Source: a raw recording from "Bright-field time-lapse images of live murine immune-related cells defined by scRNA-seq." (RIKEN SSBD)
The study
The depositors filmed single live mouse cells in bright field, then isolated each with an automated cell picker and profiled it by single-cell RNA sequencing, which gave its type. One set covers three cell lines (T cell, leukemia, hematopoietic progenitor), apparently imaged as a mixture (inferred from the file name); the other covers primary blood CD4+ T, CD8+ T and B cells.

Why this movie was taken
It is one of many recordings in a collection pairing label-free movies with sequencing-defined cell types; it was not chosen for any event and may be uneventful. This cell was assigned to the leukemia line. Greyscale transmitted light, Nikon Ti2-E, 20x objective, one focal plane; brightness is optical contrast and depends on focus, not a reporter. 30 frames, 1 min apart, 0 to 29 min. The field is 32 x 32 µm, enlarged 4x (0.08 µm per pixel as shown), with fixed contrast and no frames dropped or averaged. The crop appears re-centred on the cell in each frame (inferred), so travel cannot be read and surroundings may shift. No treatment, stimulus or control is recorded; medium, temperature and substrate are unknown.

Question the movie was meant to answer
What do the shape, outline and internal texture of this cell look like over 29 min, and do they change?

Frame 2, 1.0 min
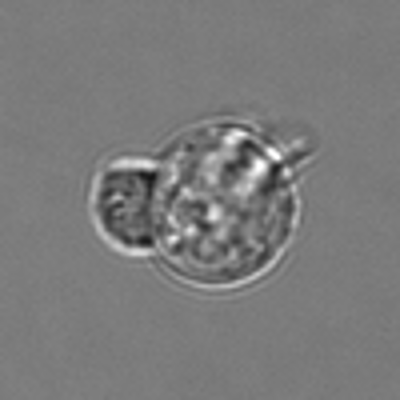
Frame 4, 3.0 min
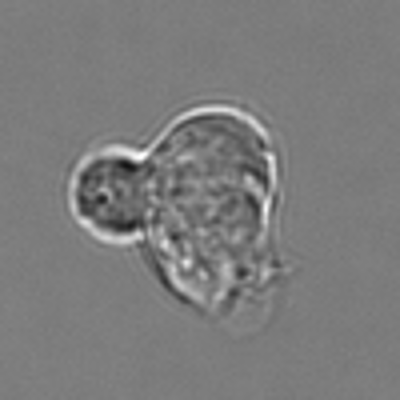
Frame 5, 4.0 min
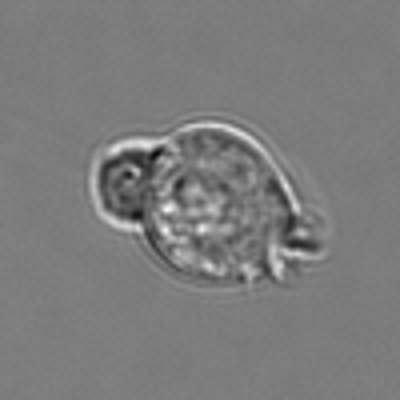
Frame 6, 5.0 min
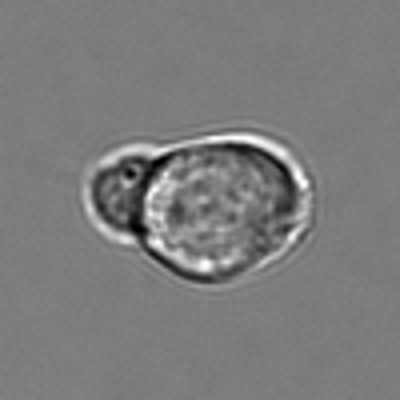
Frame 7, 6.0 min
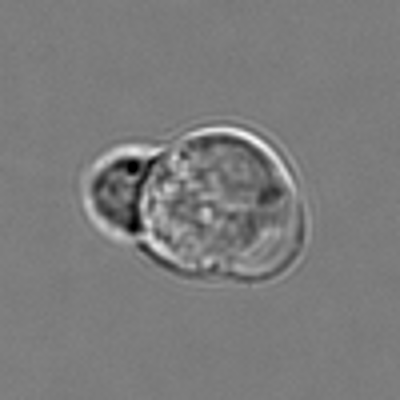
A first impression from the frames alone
The protruding site may sweep repeatedly in one rotational sense around the margin. The notes treat each change of protrusion site as a separate event, but across the whole movie many steps run in the same (clockwise as displayed) sense. The site passes from one flank to the far end and its neighbour at 1-4 min. It moves from a flank ridge through the far end to the side-facing corner and veil at 8-14 min, from the far-end bulge to spikes on the neighbouring flank at 20-22 min, and from the stalk round to a tuft at 23-25 min. New sweeps seem to restart near the original flank or far end. Lateral actin waves that circle the margin are known in other cells, so a travelling wave of excitable actin assembly is possible here. This is inference: steps in the other sense also occur (0-1, 14-16 and 28-29 min), two sites coexist at 2 and 18 min, and one frame per minute may alias a faster wave or hide random switching.

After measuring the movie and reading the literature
Protrusion site shifts; no one-way sweep found
A mouse leukemia cell keeps changing where it pushes out opposite its tail, but at one picture a minute its steps went clockwise 12 times and anticlockwise 12 times, so the suggested one-way sweep around the cell is not supported in this cell.

First, what could not be tested: motion faster than about 80 degrees per minute, the molecular cause, and rolling in depth. These need faster imaging, an F-actin reporter and z-stacks.

This leukemia cell has a rounded body, a dark lobe with a trailing thread (uropod-like, inferred), and short-lived tufts, veils, spikes and ridges opposite it. The site changes almost every minute. The question is whether it travels in one sense.

I segmented every frame, measured protrusion beyond an inscribed disc by angle, set the lobe or thread as zero, and compared the true order with shuffled frames. The centroid moved clockwise 12 times and counter-clockwise 12; the highest peak 13 and 13; asymmetry was -0.02, p 0.59. Nine settings agreed (p 0.41-0.66). Reading by eye, unblinded, gave 10 and 10, with no excess of clockwise runs.

The first reader's clockwise stretches are partly there, but the 1-4 and 8-14 min windows include reversals. Calling each return a restart makes back-and-forth movement look one-way. The lobe-thread axis does turn about 40 degrees clockwise over the movie, too slowly to explain steps of about 30 degrees a minute.

The test can find sweeps: those of 20-60 degrees per minute, added to the cell's own profiles, were always detected. Power fell to 45% at 80 and zero at 100, and sweeps filling half the time were found in about two thirds of trials.

Some measurements went the other way. Over 30 frames, successive profiles share sideways continuity in either sense (p 0.001-0.008). It is absent in frames 1-22 (p 0.25-0.62) and weak when the slow trend is kept (p 0.05-0.14), so it largely reflects late rounding-up. Among other leukemia movies, two have a trackable tail. plate13_12 steps clockwise 16 to 11 (p 0.03-0.04), and the three cells pooled 42 to 33 (p 0.038), but cross-correlation does not agree (p 0.11-0.12 and 0.29). plate11_65 has true one-minute site continuity without a preferred sense. So sites may persist or slip sideways in some cells; I do not claim random hopping for the line.

Averaging or dropped frames cannot be the cause, as none were used; one focal plane and one-minute sampling can hide or distort motion.

The record contains no such analysis and no paper was found. The nearest paper, PMC3914813, already describes transient protrusions appearing in all directions and cites circumferential waves. Nothing is left as new: this is shifting protrusive activity with no detected rotational sense in one cell.

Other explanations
1. Fast circling protrusion or wave aliased at 1 min. Cannot be tested: power 45% at 80 and 0% at 100 deg/min. Cortical waves up to about 1 um/s are reported in immune cells (PMC5762918). Against: nothing here requires it, and two sites coexist in frames 3, 14 and 19. About 7%.
2. Intermittent slow cw sweeps. For: local cw stretches (frames 2-4, 21-23); incomplete power; pooled count lean (p 0.038). Against: 12/12 in this cell, no excess of cw runs, asymmetry near zero in all settings. About 7%.
3. Short sideways movement of a site in either sense, without rotation. For: plate11_65 (p 0.02 or less) and the 30-frame test here (p 0.001-0.008). Against here: absent in frames 1-22, though power for random-sense 5-frame sweeps was 0.82-0.95 over 30 frames. This would not support a one-way sweep. Open, about 20% for frames 1-22.
4. Whole body rolls and carries a fixed tuft. Against: texture shows no consistent rotation, and the protrusion changes form. But the texture match is mostly within the null (95th percentile 0.31), so this is a weak test. Needs z-stacks. About 5%.
5. Right/left alternation. Lag-1 autocorrelation -0.04 and -0.09, no different from shuffles. Not shown.
6. Segmentation or focus artefact. The outline follows the visible edge; only late peaks of about 1 um (frames 27-30) are doubtful.
Percentages are judgements and overlap.

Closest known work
Nearest: PMC3914813 (opened), Formation of Transient Lamellipodia. States that protrusions repeatedly appear and retract in all directions, and cites lateral waves travelling around the circumference of spreading cells. Same: transient protrusions at changing places. Differs: lamellipodia of flat cells and a model; the circumferential wave it cites is not seen here. Left as new: nothing beyond a plain description of this cell.
PMC2668753 (opened): Dictyostelium pseudopods; splits about 55-60 deg to mostly alternating sides, de novo ones with no right/left bias. Same: no single rotational sense. Differs: crawling amoebae, and alternation that I do not detect.
PMC5762918 (opened): fast cortical travelling waves in stimulated immune cells, up to about 1 um/s. Differs: ventral fluorescent proteins, far faster than this sampling.
PMC9763939 (opened): leukemic B-cell lines with pronounced uropods in confinement. Differs: human cells; the passages read do not order protrusion sites.
PMC3110194 (search abstract only): zigzag turning of crawling amoebae. PMC9033267 (search abstract only): leading-edge fluctuations in HL-60 cells.

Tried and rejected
- Net angular displacement: rejected, because on a bounded arc it only measures end minus start.
- Texture rotation as a test of rolling: too decorrelated at 1 min to decide.
- plate12_15, plate1_74, plate13_24 as directional tests: no single stable axis.
- Reading the 30-frame memory (lag-0 0.21, p 0.003; sideways p 0.001-0.008) as a travelling site: rejected, because it vanishes in frames 1-22 and weakens under block shuffling (p 0.05-0.14).
- A strict claim of memoryless hopping for the whole line: rejected, because plate11_65 has site continuity (centroid lag-1 0.48, p < 0.001).
- Frames 27-30 have weak sites of about 1 um and edge-of-arc values; tests were repeated on frames 1-22 or 1-23 and on narrower arcs.
- Could the data handling create it? All 30 frames are kept, without averaging. Re-centring shifts position but not angle about the cell; my own inscribed-disc centre and axis could shift angles, and jitter of the axis did not create a bias. One focal plane projects a 3-D margin, so sites above or below the rim are missed. Sampling once a minute can alias motion, and the reader's choice of windows can create the apparent sweep. Tail positions in the two other movies and the late main axis were read by eye.

